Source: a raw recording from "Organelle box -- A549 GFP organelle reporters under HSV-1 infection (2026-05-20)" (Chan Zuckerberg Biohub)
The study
Live A549 human lung adenocarcinoma cells, each well carrying one GFP-tagged organelle marker, were left uninfected or given mCherry-tagged herpes simplex virus 1 (HSV-1) at MOI 3, and imaged on a spinning-disk confocal every 3 h. The collection pairs organelle reporters with label-free phase, a nuclear stain and a virus signal.

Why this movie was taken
It is one of 14 fields from infected well C4; 9 uninfected fields of the same marker come from well D4. Nobody chose it for what it shows. Four panels show one field: top left, GFP-tagged EEA1 (early endosomes), a maximum projection that may not span the cells' whole depth; top right, phase, one plane; bottom left, the virus's mCherry, which fills infected cells, one plane; bottom right, Hoechst (DNA), one plane. There are 3 frames, at 0, 3 and 6 h after virus was added; later frames had no cells in focus and were cut. Scale 0.349 µm per pixel. Fluorescence has gamma 0.7 and fixed contrast; the brightest parts can saturate. Bleaching, drift and focus are not corrected. Cells can move, divide or detach unseen between frames.

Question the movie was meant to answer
After virus is added, do the EEA1 signal, cell shape, nuclei or virus signal change, and if so when and in which cells?

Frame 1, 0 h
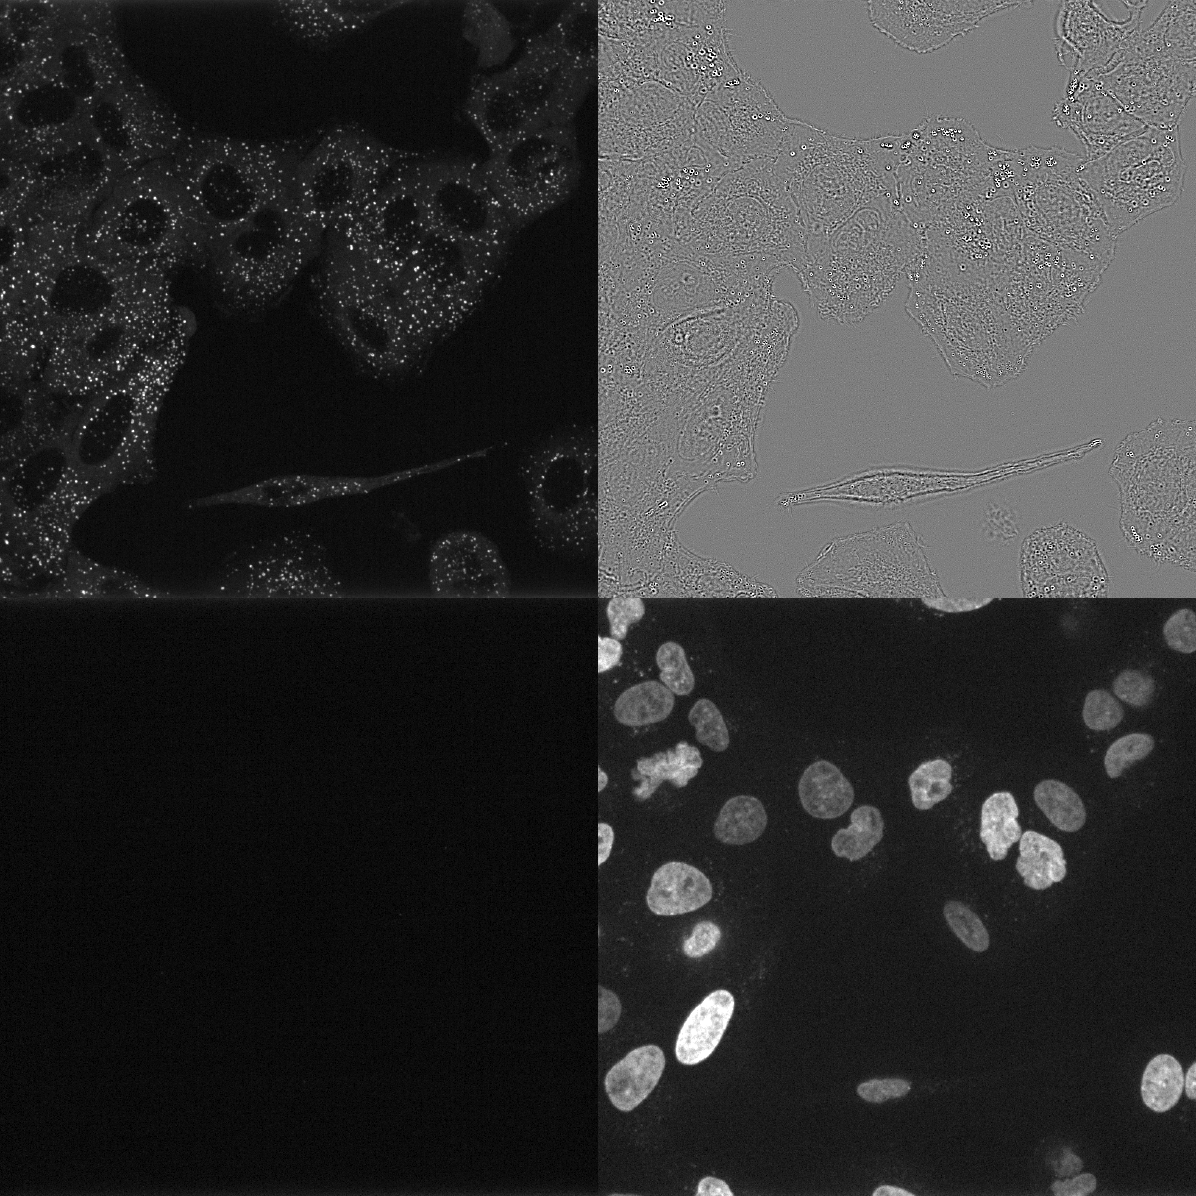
These A549 cells are lung-derived epithelial cancer cells, spread in flat, cohesive islands with free edges, plus a few separate cells, one of them a thin bipolar spindle. EEA1 is a Rab5 effector that binds PI3P on early endosomes and tethers incoming vesicles so they fuse; cargo is then sorted back to the surface or on toward lysosomes. The GFP-EEA1 here marks many discrete puncta scattered through the cytoplasm, over a faint haze that is probably unbound cytosolic protein, while nuclei are excluded. The endosomal network is therefore dispersed, with no general collapse toward the nucleus, though puncta density varies between cells.

The experiment asks whether HSV-1 disturbs this system. In other work, HSV-1 enters by fusion at the plasma membrane or after endocytosis, depending on cell type, and its capsid delivers DNA to the nucleus. Viral mCherry needs new gene expression, so its absence now is expected and does not show that cells are uninfected. At MOI 3, most cells should receive virus if the titre holds for A549.

Nuclei already differ: many are smooth ovals, others lobed, and one is deeply convoluted. With virus only just added, this is probably pre-existing cancer-cell variation, so later nuclear changes must be judged against it.

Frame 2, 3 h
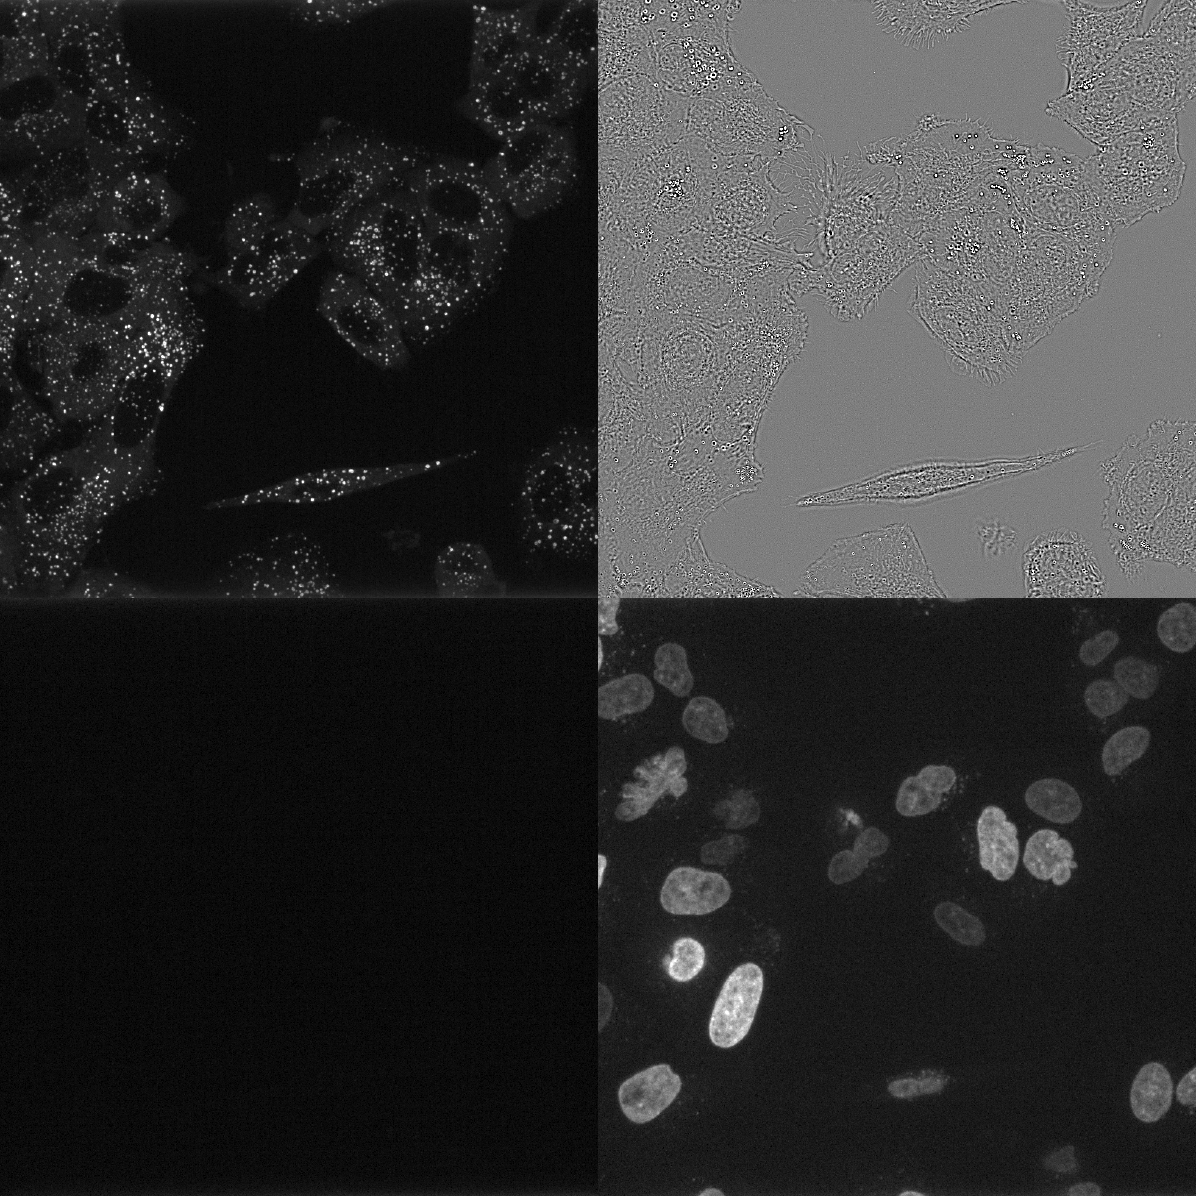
The early endosomes have grown larger and brighter without becoming clearly fewer: puncta density is steady at about 38 per 1,000 µm², while mean brightness per punctum rises by about a quarter. The spindle cell changes most, its puncta nearly threefold brighter. This fits endosome fusion or clustering, or slower onward sorting. It precedes visible mCherry here. Matched uninfected fields show no such rise, but one of two neighbouring infected fields also lacks it, so a virus effect is possible, not established.

Cells are also pulling back, whereas uninfected islands keep smooth, spread edges. The bridge between the left and central islands has broken open, with many retraction fibres across the gap. One round nucleus there is gone from its place. A contracted cell lies nearby with a small, bright DNA clump and its EEA1 puncta intact, so rounding, perhaps into division, fits better than completed death. Elsewhere, a smooth, probably raised cell at the upper right edge seems to have flattened, now showing puncta.

The deeply convoluted nucleus persists, supporting a pre-existing shape. Hoechst falls to about half in most nuclei, against a loss of 20–30% in uninfected fields. Bleaching therefore explains only part; altered dye retention or chromatin, or nuclei lifting out of plane as cells contract, could add the rest.

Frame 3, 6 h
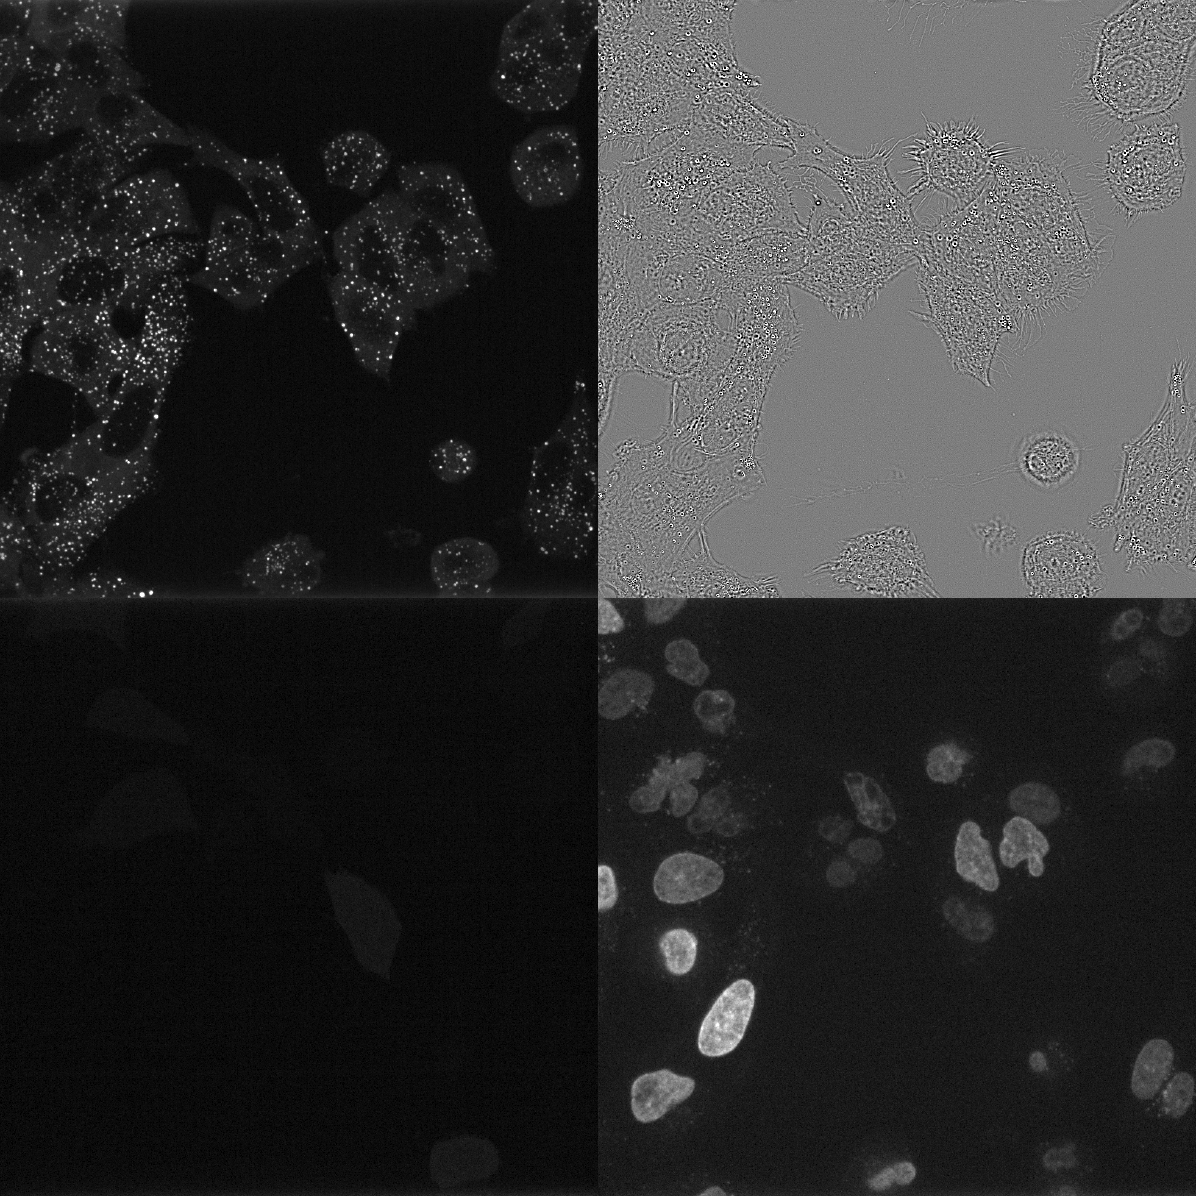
The virus has begun expressing its genes: mCherry clearly fills six cells, brightest in the pointed lower cell of the central island and a rounded one near the bottom edge, with others in the left island and at the upper edges. Fainter traces mark several more, including the spread bridge cell and rounded cells of the central and upper-right groups. The bridge cell and an upper left-island expresser have hollow-looking DNA; the pointed cell's is dim and mildly mottled. In other work, HSV-1 replication compartments push host chromatin aside, in Vero cells from about 4 h (PMC6832731), a probable cause here, although single-plane focus also matters.

Adhesion is failing more widely, while uninfected islands hold or extend their area. The spindle cell, about 110 µm long at 0 h, has rounded to under 20 µm, leaving thin fibres along its former length. It keeps its cytosolic GFP and puncta, so detachment fits better than lysis; only a small DNA body is in focus. Its mCherry is a trace near the detection limit, so infection is possible but unproven as the cause. Elsewhere cells round up, gaps open and retraction fibres fringe their edges, including cells without detectable mCherry.

EEA1 puncta persist in mCherry-positive cells without perinuclear collapse. Larger puncta remain in the left island; central cells slip back slightly but stay above their 0 h brightness.

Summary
EEA1 marks early endosomes, where incoming vesicles tether and fuse before their cargo is recycled or degraded. At 0 h these endosomes are numerous and scattered, cells lie in spread islands, and viral mCherry is absent. By 3 h puncta are larger and brighter at unchanged density, nuclear Hoechst has roughly halved, and the bridge between the left and central islands has retracted, all without detectable viral expression here. By 6 h the virus is expressing mCherry clearly in six cells and faintly in several more, while cells round up, separate and leave retraction fibres. Some mCherry-positive cells have mottled or hollow-looking nuclei. In other work, HSV-1 replication compartments displace host chromatin (PMC6832731), the probable cause here. Early endosomes remain dispersed in these cells, so gene expression has begun without gross collapse of this compartment. The retracted bridge contains a spread cell with a large, hollow-looking nucleus and faint mCherry at 6 h. The contracted cell seen there at 3 h may have respread, or a neighbour could have moved in.

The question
The movie answers it partly. Virus signal is absent at 0 and 3 h and appears by 6 h, clearest in the pointed central cell, a rounded cell near the bottom edge and left-island cells; one neighbouring infected field has a faint expresser already at 3 h. Nuclear hollowing is clearest at 6 h in the bridge cell and one upper left-island cell, both mCherry-positive. Retraction starts by 3 h and spreads by 6 h, including to cells with little or no mCherry; the former spindle cell carries at most a trace. Phase-visible cover is steady at about 66% until 3 h, then falls to 61%, while three uninfected fields gain cover with smooth edges, so retraction goes with the virus-treated well. Hoechst loss also exceeds that of uninfected fields. EEA1 puncta enlarge by 3 h, unlike in uninfected fields, but not in every infected field; at 6 h mCherry-positive cells have slightly sparser, brighter puncta, too few cells to attribute to expression. Three timepoints, faint signal, single-plane nuclei and one well per condition limit attribution to virus.

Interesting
First, some nuclei seem to become more lobed. In the bridge, a bean-shaped nucleus has two joined lobes at 3 h and two round profiles at 6 h. Cytoskeletal or lamina changes could do this, or the lobes may still join outside the plane. Confidence is moderate for the shape change, low for cause; confocal stacks with lamin labelling would test it.

Second, early mCherry expressers had among the dimmest Hoechst already at 0 h, whereas the bright nuclei stay mCherry-negative or nearly so. Across 22 followed nuclei the inverse relation is strong, though the few nuclei matched in a neighbouring infected field did not show it. Cell-cycle stage or dye efflux might accompany susceptibility, but focal height could explain it. Confidence is moderate for this field, low for cause; nuclear stacks and cell-cycle reporters across all fields would help.

Third, the spindle cell retains EEA1 puncta after rounding beside its former end, with only a small DNA body in focus. It may be dying, or its nucleus may lie out of plane. Confidence in rounding is high, in death low; a caspase reporter, membrane-integrity dye and shorter intervals would decide.

